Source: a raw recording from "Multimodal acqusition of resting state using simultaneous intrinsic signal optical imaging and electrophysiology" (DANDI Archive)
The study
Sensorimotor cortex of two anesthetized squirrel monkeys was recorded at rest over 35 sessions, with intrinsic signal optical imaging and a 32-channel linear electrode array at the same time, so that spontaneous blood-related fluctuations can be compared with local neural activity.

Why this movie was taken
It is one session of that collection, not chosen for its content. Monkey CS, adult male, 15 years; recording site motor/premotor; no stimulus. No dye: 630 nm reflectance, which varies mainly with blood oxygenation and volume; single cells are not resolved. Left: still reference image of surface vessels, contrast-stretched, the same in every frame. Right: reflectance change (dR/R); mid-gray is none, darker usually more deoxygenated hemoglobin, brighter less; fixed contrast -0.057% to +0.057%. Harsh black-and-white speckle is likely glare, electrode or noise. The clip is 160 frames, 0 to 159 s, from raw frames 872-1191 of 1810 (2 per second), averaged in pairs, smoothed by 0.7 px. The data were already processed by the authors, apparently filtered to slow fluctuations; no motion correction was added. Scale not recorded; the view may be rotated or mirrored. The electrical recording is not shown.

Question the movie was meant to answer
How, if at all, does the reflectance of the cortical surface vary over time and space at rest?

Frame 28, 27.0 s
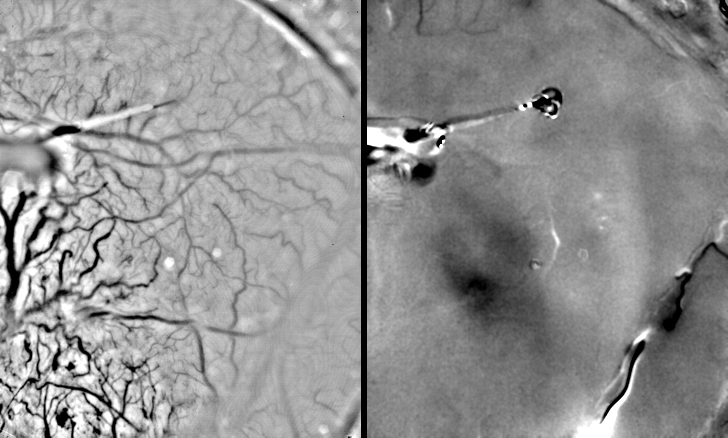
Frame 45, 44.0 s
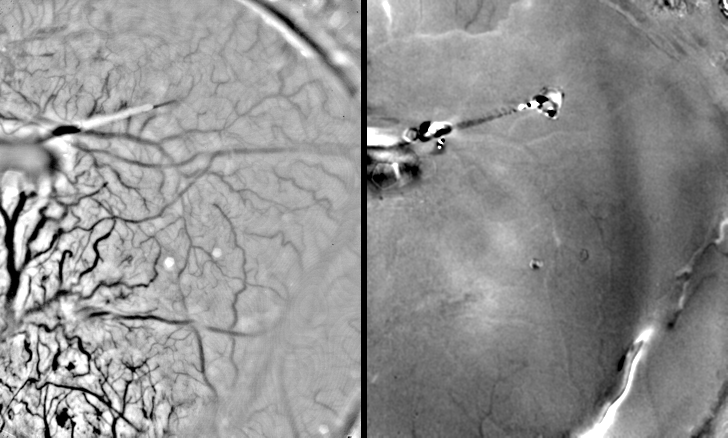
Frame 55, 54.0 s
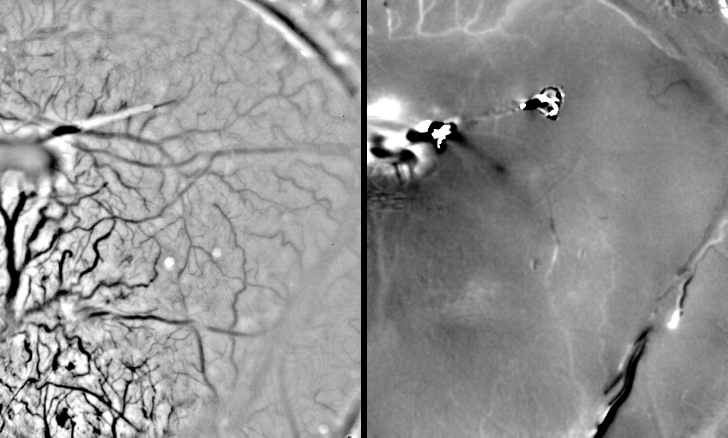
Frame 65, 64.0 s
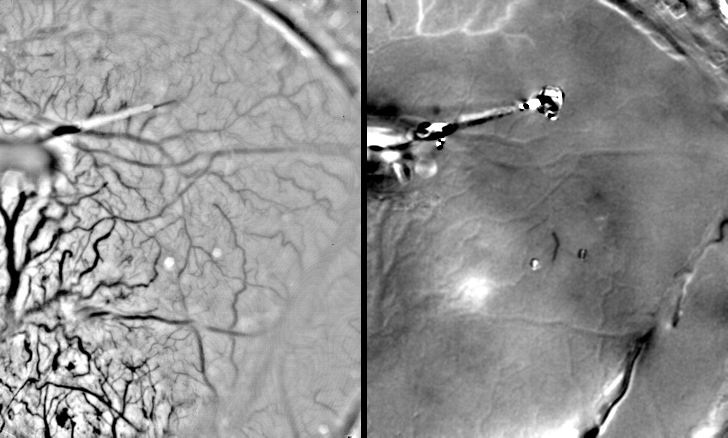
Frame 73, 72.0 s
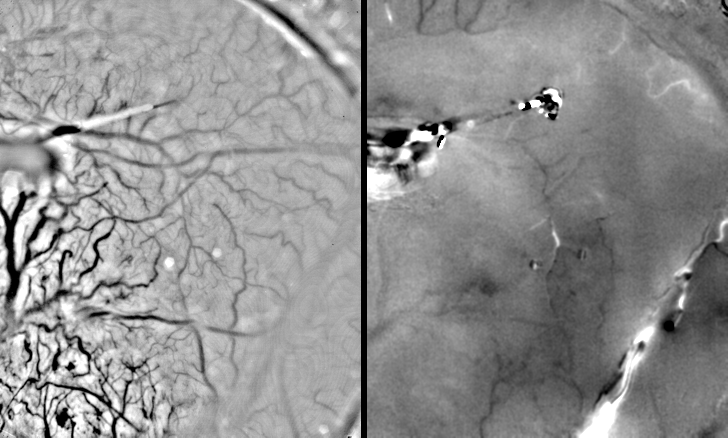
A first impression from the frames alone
One compact tissue unit repeatedly concentrates and then loses absorbing blood. The same small site is dark near 27-36, 88, 104-109 and 152-154 s and bright near 49, 63, 115-122 and 127-140 s, and it is among the strongest local tissue signals. At 40 and 159 s the clearing patch resolves into a vessel-like mesh on the branch, and at 149 s the dark state starts as a knot on that branch. The notes report that the spot also swings in another session with the electrode elsewhere. Inference: this may be the bed of one penetrating vein or arteriole with unstable supply. It is not explained by broad territorial opposition.

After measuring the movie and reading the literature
One cortex patch repeatedly darkens and brightens
In one resting anesthetized monkey, a small patch of cortex beside a small surface vessel swings slowly between dark and bright in both recordings that could be matched to it, with the electrode in different places; what drives the swings, and whether the vessel drains the patch, is not settled.

Two things limit this finding from the start. The cause cannot be tested here, because there is one wavelength and no electrical trace; and the test for venous drainage fails in one of two movies.

What is seen is clear. A small patch of motor/premotor cortex on a side branch of the dark vessel tree shows all four dark and all four bright spells that the first reader named. Its contrast with its surround has SD 0.0226%, against a control maximum of 0.0116%. The site was picked as the peak of these data, so the fair test is the second recording, 856. There the vessel maps match at 0.95 and the patch swings again with the electrode elsewhere: SD 0.0125%, above the 95th percentile of controls (0.0082%) but not the highest (0.0136%). The patch thus appears in two of two recordings where it could be found, in one monkey; two more sessions could not be aligned. In 856 the dark center wanders by up to about 20 px, so it is a recurring patch rather than a point.

A droplet or motion is unlikely: the reference shows branching vessels, and motion-like structure explains a median 7% and at most 26% of fine variance. Averaging and light smoothing cannot make the patch. The authors' filter could exaggerate the alternation and blur lags, clipping hides the peaks, and 160 s is too short to claim a period.

The favored reading is tissue with fluctuating blood oxygenation or volume, drained at least partly by the branch (about 55%). In 856 the trunk-side branch is dark as each of three dark spells wanes, by eye, and its signal, with the shared part removed, follows the core by about 3 s (r 0.70-0.77). Against this, the main movie shows no such lag (p 0.11 and 1.0); its branch carries one shared signal (r 0.93) and is dark at 140-147 s while the patch is bright or fading. In 856 the far segment is no later than the near one, and tissue beside the branch does not lead the core. Vein identity and flow direction are inferred.

The reader's stronger inferences are not supported. The patch is mostly an amplified version of its surround (R2 0.81), though its global correlation is only 0.41. One penetrating vessel with unstable supply is untested, as are neural drive, arteriolar tone and an old electrode track.

The nearest opened work, PMC6099526, describes local slow hemoglobin oscillations near 0.1 Hz in human sensorimotor cortex. What remains new is modest: a smaller, slower, vessel-linked patch found again in a second recording. No source paper could be located.

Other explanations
Drivers of the swing (rough shares, not measured):
1. Arteriolar tone changing supply (about 35%). For: slow recurrence at a vessel-linked site. Against: only 2-3% of power at 0.08-0.15 Hz and 64% (main) or 92% (856) below 0.04 Hz, so not ordinary 0.1 Hz vasomotion, although the authors' filter may shape this. Arteriole diameter not measured.
2. Local neural activity with a blood response (about 30%). For: patchy, fixed site. Against: nothing measured; electrical data not shown and no contact near the spot.
3. Amplified focus of a wider swing (about 25%). For: R2 0.81 with the surround. Against: global correlation 0.41, residual SD 0.016%. The reader's statement that territory does not explain it is too strong.
4. Old electrode track, microbleed or abnormal vessel (about 10%). Earlier penetrations are unrecorded; not excluded.
Artefacts: droplet, glare, focus or motion under 5% (no isolated object in the reference, low motion R2, return at the same vessels under a shifted view).
Processing: averaging two frames and 0.7 px smoothing cannot make a patch about 30 px wide at fixed vessels. The authors' slow filter could produce or exaggerate alternation of dark and bright and smear lags by seconds. Clipping hides peak amplitude and shape. The 160 s excerpt holds only a few cycles, so no period is claimed.

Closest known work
Nearest: PMC6099526 (opened, passages read): human cortex, hyperspectral imaging; slow spontaneous oxy/deoxyhemoglobin oscillations confined to local regions, in three of four patients near the motor/somatosensory strip. Same: localized spontaneous hemoglobin swings in sensorimotor cortex. Differs: narrow-band near 0.1 Hz, regional. Left as new: a small patch tied to identified surface vessels, slower, found again in a second recording of the same monkey.
PMC12715225 (opened, passages): rat vasomotion near 0.1 Hz, territory-wide along the middle cerebral artery; deoxyhemoglobin aligned with draining veins.
PMC8282088 (opened, passages): 1/f-like cortical oxygen changes in mice not reflecting neural activity, possibly red-cell spacing; point electrodes.
PMC12340613 (opened, passages): capillary stalls lower oxygen and recur in the same capillaries; none became hypoxic under 1% isoflurane; single-capillary scale.
PMC11814472 (opened, passages): review of hypoxic pockets, 20-200 um. The primary report, PMC11251491, could not be opened.

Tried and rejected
SIFT registration unavailable; masked correlation used instead. Registration of 851 and 853 failed. Trunk versus core cross-correlation uninformative (0.21 near zero lag, about -0.33 at -12 s). Downstream residual lag negative in the main movie. Near-to-far lag 0 s in both movies; upstream-to-near lag 0 s (main), +1 s (856). Core versus upstream contrast: significant in the main movie (lag -2 s, r 0.52), not in 856 (lag -3 s, r 0.45, p 0.14). First script stopped on a formatting error and was partly rerun. Last search refused, limit reached.

